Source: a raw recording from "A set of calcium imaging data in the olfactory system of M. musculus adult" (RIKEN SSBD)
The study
In vivo two-photon GCaMP imaging of the adult mouse olfactory system (sensory neurons, their axon terminals in glomeruli, mitral/tufted cells), comparing activity during nasal airflow and during odors at several dilutions.

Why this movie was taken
It is one recording of a series, a narrow strip scanned fast enough to follow single sniff cycles. The mouse is alive and tracheotomized; GCaMP3 (brighter when calcium rises) is in mitral/tufted cells, here probably dendrites in glomeruli (inferred). Odor: benzaldehyde 1:100 (inferred from the file label), for 12 s. Stimulus times are not recorded; onset is estimated at about 55 s, so the end would be near 67 s. Artificial sniffing, one cycle per 0.6 s (inferred); no airflow trace. Both panels show the same 175 x 24 µm strip. Top: fluorescence, gray, lightly smoothed. Bottom: dF/F against the mean of 48-53 s, 4 µm blur: black no change, red +30%, yellow +80%, white +150% or more, blue -25%, cyan -50%. 248 frames, 0.113 s apart, each the mean of 4 scans, from 48.0 to 75.8 s of an 81 s recording. No motion or bleaching correction; detector offset not subtracted. Not selected for its content; it may be uneventful.

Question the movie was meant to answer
Does fluorescence in the strip change around the odor period or with the sniff cycle, and if so where, when and in which direction?

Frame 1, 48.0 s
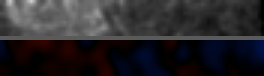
Mitral and tufted cells, the output neurons of the olfactory bulb, are probably seen here through their apical dendrites. Each cell typically sends one tuft into one glomerulus, where it receives glutamate from sensory axons that share a single odorant receptor. Resting GCaMP3 fluorescence supports that layout: a brighter, mottled domain about 70 µm across, a plausible size for a mouse glomerulus, ends at an oblique edge against dimmer neuropil. The dimmer tissue could be a neighbouring glomerulus with less indicator or the space between glomeruli, so its brightness does not tell us how active it is.

In other work, sensory neurons respond to odor and also to airflow pressure, so their input can arrive in time with the sniff, while periglomerular and granule cells inhibit the mitral/tufted cells. Benzaldehyde could therefore raise dendritic calcium, lower it, or change how it follows the 0.6 s cycle.

The tissue is now at its pre-odor baseline, about 7 s before the estimated onset. Calcium is close to its reference level, marginally higher in parts of the bright domain and marginally lower in much of the dim neuropil. This could be one phase of a sniff, spontaneous activity or photon noise, and one frame cannot separate them.

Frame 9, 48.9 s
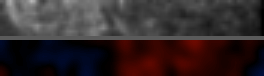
Calcium in the two tissue domains appears to be fluctuating separately before any odor is expected. The bright, probable glomerulus rises together to about 8% above baseline by 48.6 s, then falls slightly below it by 48.8 s. The dimmer neuropil is raised about 5% around 48.3 s, dips at 48.6 s and is raised again, to 5-8%, at 48.8-48.9 s. Because each domain changes largely as a unit and the split follows their border, independent photon noise is now a weaker explanation.

The dim neuropil's two rises are about 0.5-0.6 s apart, close to one artificial sniff. Airflow-driven input could therefore be reaching the two territories at different phases, as is known for mitral/tufted cells of different glomeruli. However, this is only about one and a half cycles. The bright domain's fall within about 0.2 s is also quick for GCaMP3, so small tissue movements in depth could contribute. Repeated cycles with the same lag would support sniff locking.

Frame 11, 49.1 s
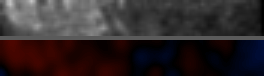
The two territories have swapped state again, as expected if airflow drives their mitral/tufted dendrites at different phases of the sniff. Calcium in the bright, probable glomerulus climbs from about 2% below baseline to about 6% above it between 48.9 and 49.1 s. The dimmer neuropil is still raised at 49.0 s, then falls back to a patchy mix around baseline, lowest at its far end.

The bright domain's previous high and the neuropil's previous dip both came near 48.6 s, so each pattern recurs after about 0.5 s, close to the 0.6 s cycle. This modestly strengthens sniff locking, but two cycles cannot establish it. With the territories nearly in antiphase, it is also unclear which one leads.

The glomerular border stays in place, which argues against a large sideways shift. Breathing-like or pulsatile movement in depth could still produce such small, opposite changes. Because odor is not expected yet, this is baseline variation rather than a benzaldehyde response.

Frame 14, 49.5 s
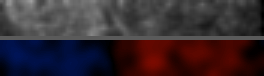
The two territories have exchanged states once more, and the dimmer neuropil now enters its third rise. Calcium in the bright, probable glomerulus falls from about 6% above baseline at 49.1 s to near baseline at 49.2 s, then about 6% below it by 49.5 s. The neuropil stays near baseline until 49.2 s, then rises across most of its extent to about 9%, reaching about 14% in a patch near the glomerulus. The division again follows the oblique glomerular border.

The neuropil's rises are now about 0.5-0.6 s apart over three cycles, which strengthens the rhythm. Sniff-driven input arriving at different phases is a good candidate, perhaps sharpened by inhibition between glomeruli. Yet rhythm alone cannot prove it: a tracheotomized mouse still breathes through its trachea, possibly at a similar rate, and could move the tissue slightly in depth. The bright domain's fall is slower than before, easier to reconcile with GCaMP3 kinetics. Odor is still not expected.

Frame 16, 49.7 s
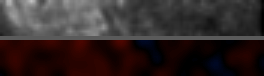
The probable glomerulus begins its third rise as calcium in the dimmer neuropil declines. The glomerular dendrites go from about 6% below baseline at 49.5 s, through baseline at 49.6 s, to about 5% above it at 49.7 s. Over the same 0.2 s the neuropil falls from about 9% above baseline to a patchy mix around it. The glomerulus was last raised at 49.1 s, so its rhythm also fits the 0.6 s cycle, although its peak may still be to come.

The split is less clean this time: a weak rise extends past the oblique border into the adjacent tissue, and at 49.6 s that tissue is already raised while the glomerulus is not. The neuropil's fall and the glomerulus's rise simply overlap here, as expected if the two rhythms are offset by less than half a cycle rather than being exact opposites. The glomerular edge looks crisper as its signal rises; brighter dendrites against diffuse background would do that, although slight movement in depth is not excluded. This is still pre-odor variation.

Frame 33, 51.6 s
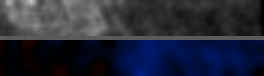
The two territories keep alternating, now on a slightly lower baseline. GCaMP3 signal in the probable glomerulus peaks near 49.8, 50.3, 50.9 and 51.5 s and is low near 50.0, 50.6 and 51.3 s, while the dimmer neuropil mostly does the reverse. The mean spacing of about 0.6 s, over several more cycles, makes a rhythm at the artificial-sniff rate much more convincing.

The rhythm looks more like calcium than movement. At each high the whole glomerulus gains signal, most in its brightest dendrites, and no part of it dims; the neuropil behaves the same way at its own highs. Tissue sliding through the focal plane should brighten some structures while dimming others. The border also stays within about 0.3 µm of its place and does not shift in step with the signal. The crisper mottling at each high is therefore probably dendrites brightening against a diffuse background. A small movement in depth cannot be excluded.

Both territories also reach weaker highs: by 51.6 s the glomerulus regains only baseline, and the neuropil lies about 8% below it. Reduced spontaneous activity, slow focal drift or bleaching could explain this decline, which precedes the expected odor and so should not be read as benzaldehyde inhibition.

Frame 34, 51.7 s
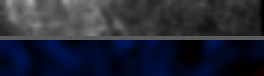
The two territories swap direction again, continuing the roughly 0.6 s alternation. Within a single 0.11 s step, GCaMP3 signal in the probable glomerulus slips from about baseline to about 4% below it, up to 7% in places. The dimmer neuropil recovers from about 8% below baseline to about 3% below it, reaching baseline in patches toward its far end. Neither territory is clearly above baseline, consistent with the slow decline noted before.

Each step is small and close to the frame-to-frame flicker, so it adds one more turn of the cycle rather than a new event. Its size and timing match the earlier turns: the glomerulus peaked near 51.5 s and is now about a third of a cycle past that. The whole glomerulus dims while keeping its mottling and border in place, which suits a fall in dendritic calcium and gives no sign of new tissue entering the plane. Odor is still not expected.

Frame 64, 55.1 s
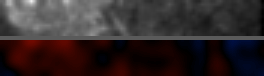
The pre-odor alternation continues for another five or six sniffs without a real trend. GCaMP3 signal in the probable glomerulus peaks about every 0.6 s, near 52.2, 52.7, 53.3, 54.0, 54.5 and 55.1 s, at 3-9% above baseline, and falls to 2-5% below it between peaks. Averaged over whole cycles it shifts only from about 1% below baseline to 2% above, so the high glomerular signal at 54.0-54.5 s is two crests of the rhythm, with a trough near 54.2 s, rather than a slow recovery.

The dimmer neuropil oscillates too, with its lowest dips, about 5-7% below baseline, at 53.4 s and 53.8-54.1 s, and small highs of about 3-4% near 54.3 and 54.9 s. Its cycle average sinks to about 4% below baseline around 53-54 s and then returns to it, so bleaching alone cannot explain that dip; spontaneous dendritic activity or slight drift could.

None of this is benzaldehyde excitation: the glomerular crest at 55.1 s arrives on schedule and is no higher than the ones before it. The neuropil's highs come about 0.2-0.3 s before the glomerular ones, so both territories can be briefly raised together, as around 55.0-55.1 s. Airflow-driven input reaching them at different phases remains the simplest explanation.

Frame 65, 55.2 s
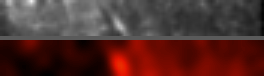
The dimmer neuropil begins a rise that does not belong to its rhythm, probably the first benzaldehyde-evoked input. Within one 0.11 s step, GCaMP3 signal goes from a patchy mix around baseline to roughly 10-20% above it across the neuropil, including the far end that had been slightly below baseline. The oblique process just outside the glomerular border, perhaps a mitral/tufted dendrite, changes most, reaching about 30-35% above baseline and looking brighter and sharper. The bright glomerulus stays about 4-6% above baseline, near its usual crest.

This falls at the estimated odor onset. The neuropil's last turn to rise came near 54.9-55.0 s, so at 55.2 s it should have been near a low, and even its strongest earlier turns averaged only about 9%. The size and the timing therefore both argue against an ordinary turn of the alternation. Odor carried in on an inhalation would arrive at a fixed point of the sniff, ahead of the next expected rise.

The thin process could also have brightened by moving into focus, but the neuropil for about 90 µm beyond it rises in the same step. A rise that persists or grows through several cycles would confirm an odor response.

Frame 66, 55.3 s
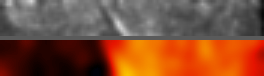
The dimmer territory is now responding far beyond its earlier rhythm, probably because benzaldehyde-driven receptor axons are exciting its mitral/tufted dendrites. In one 0.11 s step, GCaMP3 signal there climbs from roughly 10-20% to about 40-60% above baseline, highest beside the oblique process. Its earlier turns averaged no more than about 9%. The far end appears to rise less, but it is also the dimmest tissue, where the uncorrected detector offset most dilutes a fractional change; the true rises are larger everywhere, most of all there. The neighbouring bright glomerulus stays about 5% above baseline, so the response stops sharply at the border.

This selectivity is expected if the two territories receive axons carrying different odorant receptors. It makes the dimmer tissue more likely a second, responsive glomerulus, or part of one, than empty space between glomeruli. I will call it the responsive territory.

Tissue movement now explains little, because the rise spans about 90 µm while the glomerulus next to it barely changes. A strong sniff-driven burst at odor onset is possible; persistence over several cycles would establish a sustained odor response.

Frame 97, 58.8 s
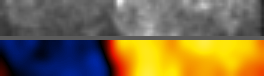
Benzaldehyde now holds the responsive territory's dendrites in sustained excitation, delivered sniff by sniff. GCaMP3 signal there reaches about 80% above baseline in a first burst at 55.5 s and about 110% at 56.1 s, then pulses every 0.6 s, with crests of 100-110% and lows of about 70-85% through 58.8 s. All parts of the territory pulse together, so each artificial inhalation probably brings a fresh burst of receptor-axon input on top of calcium left from the last. The crests are already shrinking slightly, which suggests adaptation or growing inhibition.

The oblique process behaves differently. It peaks at about 110% near 56 s, then fades from 57 s and no longer stands out by about 58.6 s, leaving the territory's rounded edge. The bright spot and neuropil beside it keep their brightness and place, and the fade recurs with the same timing in the other benzaldehyde trials of this field. This is therefore probably a transient, adapting response of one dendrite rather than focal drift.

The bright glomerulus goes the other way within the first second, settling about 8-9% below baseline by 57 s. Inhibition through periglomerular, short-axon or granule cells could do this. In other mouse work, however, suppressed mitral/tufted glomeruli nearly always also lost glutamate input (PMC8059884), so weaker receptor-axon drive is an equal candidate.

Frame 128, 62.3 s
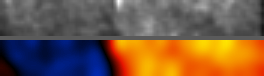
The responsive territory's excitation is waning steadily while benzaldehyde should still be flowing. GCaMP3 signal in its dendrites still pulses with every 0.6 s cycle, but the crests fall from about 97% above baseline at 59.0 s to about 80% at 62.1 s and the lows from about 70% to 58%. Averaged over whole cycles it declines from roughly 85% to 70%. The pulses themselves shrink little, so most of the loss is in the level that calcium keeps between sniffs. Adaptation of receptor axons is a good candidate: in other mouse work, habituation over tens of seconds of odor was largely peripheral (PMC4585128). Growing inhibition could add to it.

The rounded edge and the bright spot beside it hold their place and form, so focal drift is unlikely. The bright glomerulus stays about 6-10% below baseline, neither deepening nor recovering, and its own sniff rhythm is reduced to about 1%, from about 4% before odor. Benzaldehyde therefore seems to take away its airflow-timed signal as well as lower its level. Its decrease does not visibly track the neighbour's waning response; sustained inhibition or reduced receptor-axon input could hold it down.

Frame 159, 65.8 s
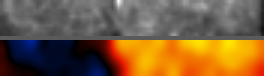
Benzaldehyde's excitation of the responsive territory keeps adapting slowly under strong sniff-timed pulses. GCaMP3 crests in its dendrites fall from about 80% above baseline at 62.6 s to 67% at 65.7 s, and the lows from about 55% to 43%; the cycle average goes from roughly 69% to 58%. The level at 64.7 s lies near one of those lows, so it is not a separate dip. The swing of about 25% within each cycle hardly changes, so each sniff still delivers a similar burst while the underlying calcium level sinks. Slow adaptation of receptor axons or growing inhibition both fit.

The bright glomerulus stays about 6-11% below baseline until 65.4 s, then rises by about 5 points to 3% below it by 65.8 s, becoming slightly positive in part of the side facing its neighbour. Because the responsive territory stays active and odor should still be flowing, this does not look like release from inhibition at offset. The glomerular mottling and the dark gap at the border also become clearer, as expected when dendrites regain signal, although movement in depth could explain a single rise.

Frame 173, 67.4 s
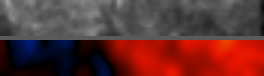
Benzaldehyde drive to the responsive territory appears to be ending, close to the estimated odor offset. Until 66.8 s its dendrites still pulse with the sniff rhythm: GCaMP3 signal peaks at about 67-70% above baseline at 65.7, 66.2 and 66.8 s and falls to about 42-46% between. The next high was due near 67.4 s, but the signal instead keeps falling, from about 40-45% at 67.1 s to mostly 20-35%. Receptor axons probably stopped delivering odor-driven bursts, leaving dendritic calcium and the indicator to decay.

The bright glomerulus stays about 4-8% below baseline until 67.0 s, rises to about 3% above it at 67.1-67.2 s, then is mixed around it at 67.4 s. This small rise coincides with the missing burst next door. Weakening lateral inhibition could explain it, and so could receptor-axon input returning to the glomerulus. Recovery lasting several cycles would support either of these over a passing fluctuation.

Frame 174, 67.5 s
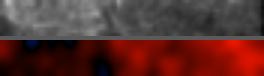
The responsive territory keeps losing its odor-evoked calcium, which supports the view that benzaldehyde-driven input has stopped. GCaMP3 signal in its dendrites falls within 0.11 s from mostly 20-35% to about 11-20% above baseline, while the far end holds nearer 25%. The sniff-timed high due near 67.4 s has still not come. The fall is broad but uneven, so some dendrites at the far end may have kept more calcium, or cleared it more slowly.

The step continues a smooth decay: since 67.0 s the signal nearer the glomerulus has gone through about 52, 40, 30, 23 and 15% in successive frames, halving roughly every 0.3 s. No pulse or extra drop interrupts it, so the sniff rhythm seems to have left this territory together with the odor. The decay is brisk for GCaMP3 but plausible if input has ceased and calcium is heading toward or below its pre-odor level.

The bright glomerulus moves the opposite way, from about 2% below baseline to about 5% above it, with a crisper edge. Fading lateral inhibition or returning receptor-axon input could raise it, as could its own sniff phase; only recovery that outlasts the next cycle would separate these.

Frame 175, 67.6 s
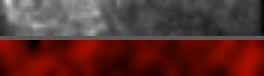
The responsive territory's dendrites are nearing their pre-odor calcium level, while the bright glomerulus rises clearly above its own. GCaMP3 signal in the responsive territory eases from about 11-20% to mostly 6-15% above baseline, with the far end still highest at 13-21%. Receptor-axon drive has probably stopped, so the remaining calcium is being cleared, and the far end is still the last to lose it.

The bright glomerulus climbs across most of its extent from about 5% to about 14% above baseline, up to 19% in places, so the two territories no longer differ sharply in their change from baseline. This already exceeds its pre-odor crests, which averaged no more than about 9%, whereas during odor it stayed below baseline until about 67 s. Fading lateral inhibition with some rebound excitation, or renewed receptor-axon input, could explain that. The rise comes roughly one cycle after its 67.1 s high, so it is probably a sniff-timed crest riding on a recovering level. Its next low will be more telling: staying above the odor-period lows would favour lasting recovery.

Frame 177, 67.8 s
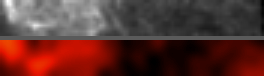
The bright glomerulus now exceeds its usual rhythm, while the responsive territory's dendrites return almost to pre-odor calcium. GCaMP3 signal in the glomerulus jumps from about 14% to about 24% above baseline by 67.7 s and holds there at 67.8 s, reaching about 35-40% at its outer rim and in a bright streak that may be a dendritic branch. Its pre-odor crests averaged only 3-9%, so sniff phase alone cannot explain this. Release from lateral inhibition with rebound firing, an odor-offset response of its own, or renewed receptor-axon input could raise calcium this way. The whole glomerulus gains, with the largest gains in its brightest dendrites, as expected if calcium rises in processes that hold the most indicator; movement into focus is a weaker explanation.

The responsive territory falls to about 3-6% above baseline, except the far end at 7-17%, consistent with calcium clearance after input stops. Its decay has run smoothly through this step without a pulse, so its next turn to rise will show whether any airflow or odor drive remains.

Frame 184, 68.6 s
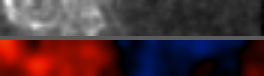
The bright glomerulus keeps its raised calcium through a low of the rhythm, which favours lasting release from inhibition or an odor-offset excitation. GCaMP3 signal there falls from about 24% above baseline to about 13% at 68.0 s, is back at about 32% by 68.3-68.4 s, with hotspots above 40%, then eases to about 21% by 68.6 s. Even this low lies above its odor-period level and its pre-odor crests, so the sniff rhythm now rides on a higher level. Rebound firing is possible, and so is stronger sniff-timed receptor-axon input. Gains remain largest in the brightest rim and streak, where most indicator sits, so they do not require focal drift.

The responsive territory goes the other way, slipping to about 3-5% below baseline, except the far end, which stays slightly raised. No rise accompanies the glomerular low, so sniff-driven input is probably weak there. Because its neighbour in the same strip still swings with each sniff, movement shared by the tissue is a poor explanation for that swing. Post-odor suppression could explain the undershoot, but it is still no deeper than the pre-odor dips.

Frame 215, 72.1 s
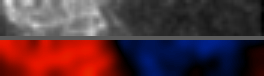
The bright glomerulus's dendrites now hold a high-calcium state with a strong sniff rhythm, about 5 s after estimated odor offset. GCaMP3 signal there swings every 0.6 s between crests of about 39-43% above baseline and lows of about 24-29%, a swing nearly twice its pre-odor one and at about the same phase of the cycle. Both the level and the swing are raised, so each sniff probably brings more excitation than before odor. A brief rebound from inhibition would probably have faded by now; prolonged offset excitation, renewed and stronger receptor-axon input, or odor lingering in the nose and reaching other receptors fits better.

The responsive territory stays about 6-7% below baseline, with its far end near baseline, and its sniff rhythm has disappeared, having been about 3% before odor. The two losses together point to reduced airflow-driven input as well as lower resting calcium. Post-odor suppression, adapted receptor axons or inhibition from its active neighbour could explain this. Because the neighbour pulses strongly in the same strip while this territory does not, tissue movement cannot be the main source of the rhythm.

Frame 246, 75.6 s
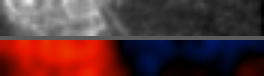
The bright glomerulus's dendrites keep raised calcium to about 8-9 s after estimated odor offset, but now with a slow decline. GCaMP3 crests there fall from about 38% above baseline at 72.5 s to about 31% at 75.5 s and the lows from about 24% to 21%, with the 0.6 s rhythm continuing throughout. A single rebound burst cannot easily explain so long an elevation. Prolonged offset excitation, lingering odor or a changed resting drive remain possible, and a gradual fade suits any of them better than a fixed focal shift.

The responsive territory stays about 6-7% below baseline until about 74.3 s, then climbs over the next two cycles to about 3% below it by 75.2-75.6 s, with its far end at baseline. Bleaching would not reverse in this way. Fading post-odor suppression, or recovery of adapted receptor axons, fits better, and the same late recovery appears in the other benzaldehyde trials of this field. Its sniff rhythm has not visibly returned.

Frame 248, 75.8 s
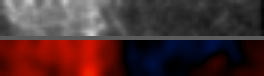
The bright glomerulus enters another low of its rhythm while keeping most of its raised post-odor level. GCaMP3 signal in its dendrites drops from about 28% above baseline to 20% by 75.7 s and 19% by 75.8 s, with one patch near the border holding nearer 30%. Even this low exceeds its pre-odor crests and all of its odor-period values, so sampling only at high phases did not create the sustained elevation. The step has the same size and timing as the falls in every preceding cycle, and the whole glomerulus dims in place, so it is best read as the regular sniff-timed fall in dendritic calcium.

The responsive territory reaches baseline at 75.7 s and lies within about 2% of it at 75.8 s. This completes a gradual recovery from its post-odor suppression that began about 1.3 s earlier and has now lasted more than two sniffs. There is still no clear return of its sniff rhythm and no sign of renewed odor drive, so resting calcium seems to be recovering before airflow-driven input does.

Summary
Mitral/tufted cells send apical dendrites into glomeruli, where receptor axons excite them and local interneurons inhibit them. The strip probably shows two such territories meeting at an oblique border: one with bright resting GCaMP3, one dimmer. From 48 to 55 s both oscillated by about 3-5% either side of their mean every 0.6 s, the glomerulus lagging the dim territory by about 0.2 s, as artificial sniffing would produce.

At 55.2-55.3 s, calcium in the dim territory's dendrites rose abruptly, probably through benzaldehyde-driven axons. It reached about 110% above baseline by 56.1 s, then pulsed with every sniff while adapting: crests fell from about 110% to 67-70% and lows from about 85% to 42% by 66.8 s. It then decayed to near baseline by 67.8 s, stayed 6-7% below it with no sniff rhythm, and recovered after about 74.3 s. The detector offset is not subtracted, so true fractional changes are larger.

The bright glomerulus did the opposite: about 6-11% below baseline during most of the odor, above it from 67.5 s, then swinging between about 20-29% and 31-43% each sniff from 68.6 s to the end. Lateral inhibition followed by release fits the switch, but so does a fall and later return of its receptor-axon input; in other mouse work, mitral/tufted suppression nearly always went with reduced glutamate input (PMC8059884).

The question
Yes for the odor. The dim territory is near baseline until 55.1 s, strongly raised from 55.3 to about 67 s, and back near baseline by 67.8 s; the bright glomerulus goes down during odor and up after it. Onset and offset match the estimated times, although these are not recorded. Three other benzaldehyde trials of this field repeat the strong response, its adaptation and the late glomerular rise; the glomerular decrease is variable.

Very probably yes for the sniff cycle. A 0.6 s rhythm is present before odor in both territories, during odor mainly in the dim one, and after odor only in the bright one. It keeps nearly the same phase in each territory before and after odor onset or offset, and in all four trials odor excitation begins at about the same phase, as a machine-driven airflow predicts and free breathing does not. Whole territories brighten and dim with no matching sideways shift, and each can pulse while its neighbour does not, so movement is not the main cause. An airflow trace is still needed for proof.

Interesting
1. The bright glomerulus outlasts the odor, with a raised level and nearly twice its pre-odor sniff swing, fading only slowly to the end at 75.8 s. Prolonged offset excitation, lingering odor or stronger receptor-axon drive could explain it. It recurs in all four trials, but in one of them the glomerulus already began rising several seconds before odor ended, so it is not strictly an offset response. Blank-air trials, an odor sensor and glutamate imaging would test it.

2. The two territories follow the sniff at different phases, and odor changes how strongly each does so: the rhythm grows in the responsive one and shrinks in the other, then the reverse. Their receptor axons could respond differently to airflow and odor. I am confident of the rhythm and fairly confident that it is calcium. Stopping or changing the artificial sniff rate would settle it.

3. The oblique process at the border responds only transiently: it peaks near 56 s and no longer stands out by about 58.6 s, while the adjoining territory stays active for 8 s more. The same happens in all four trials, so a rapidly adapting dendrite is more likely than focal drift. Whether it belongs to a mitral, tufted or other cell is unknown; labelling single cells would tell.

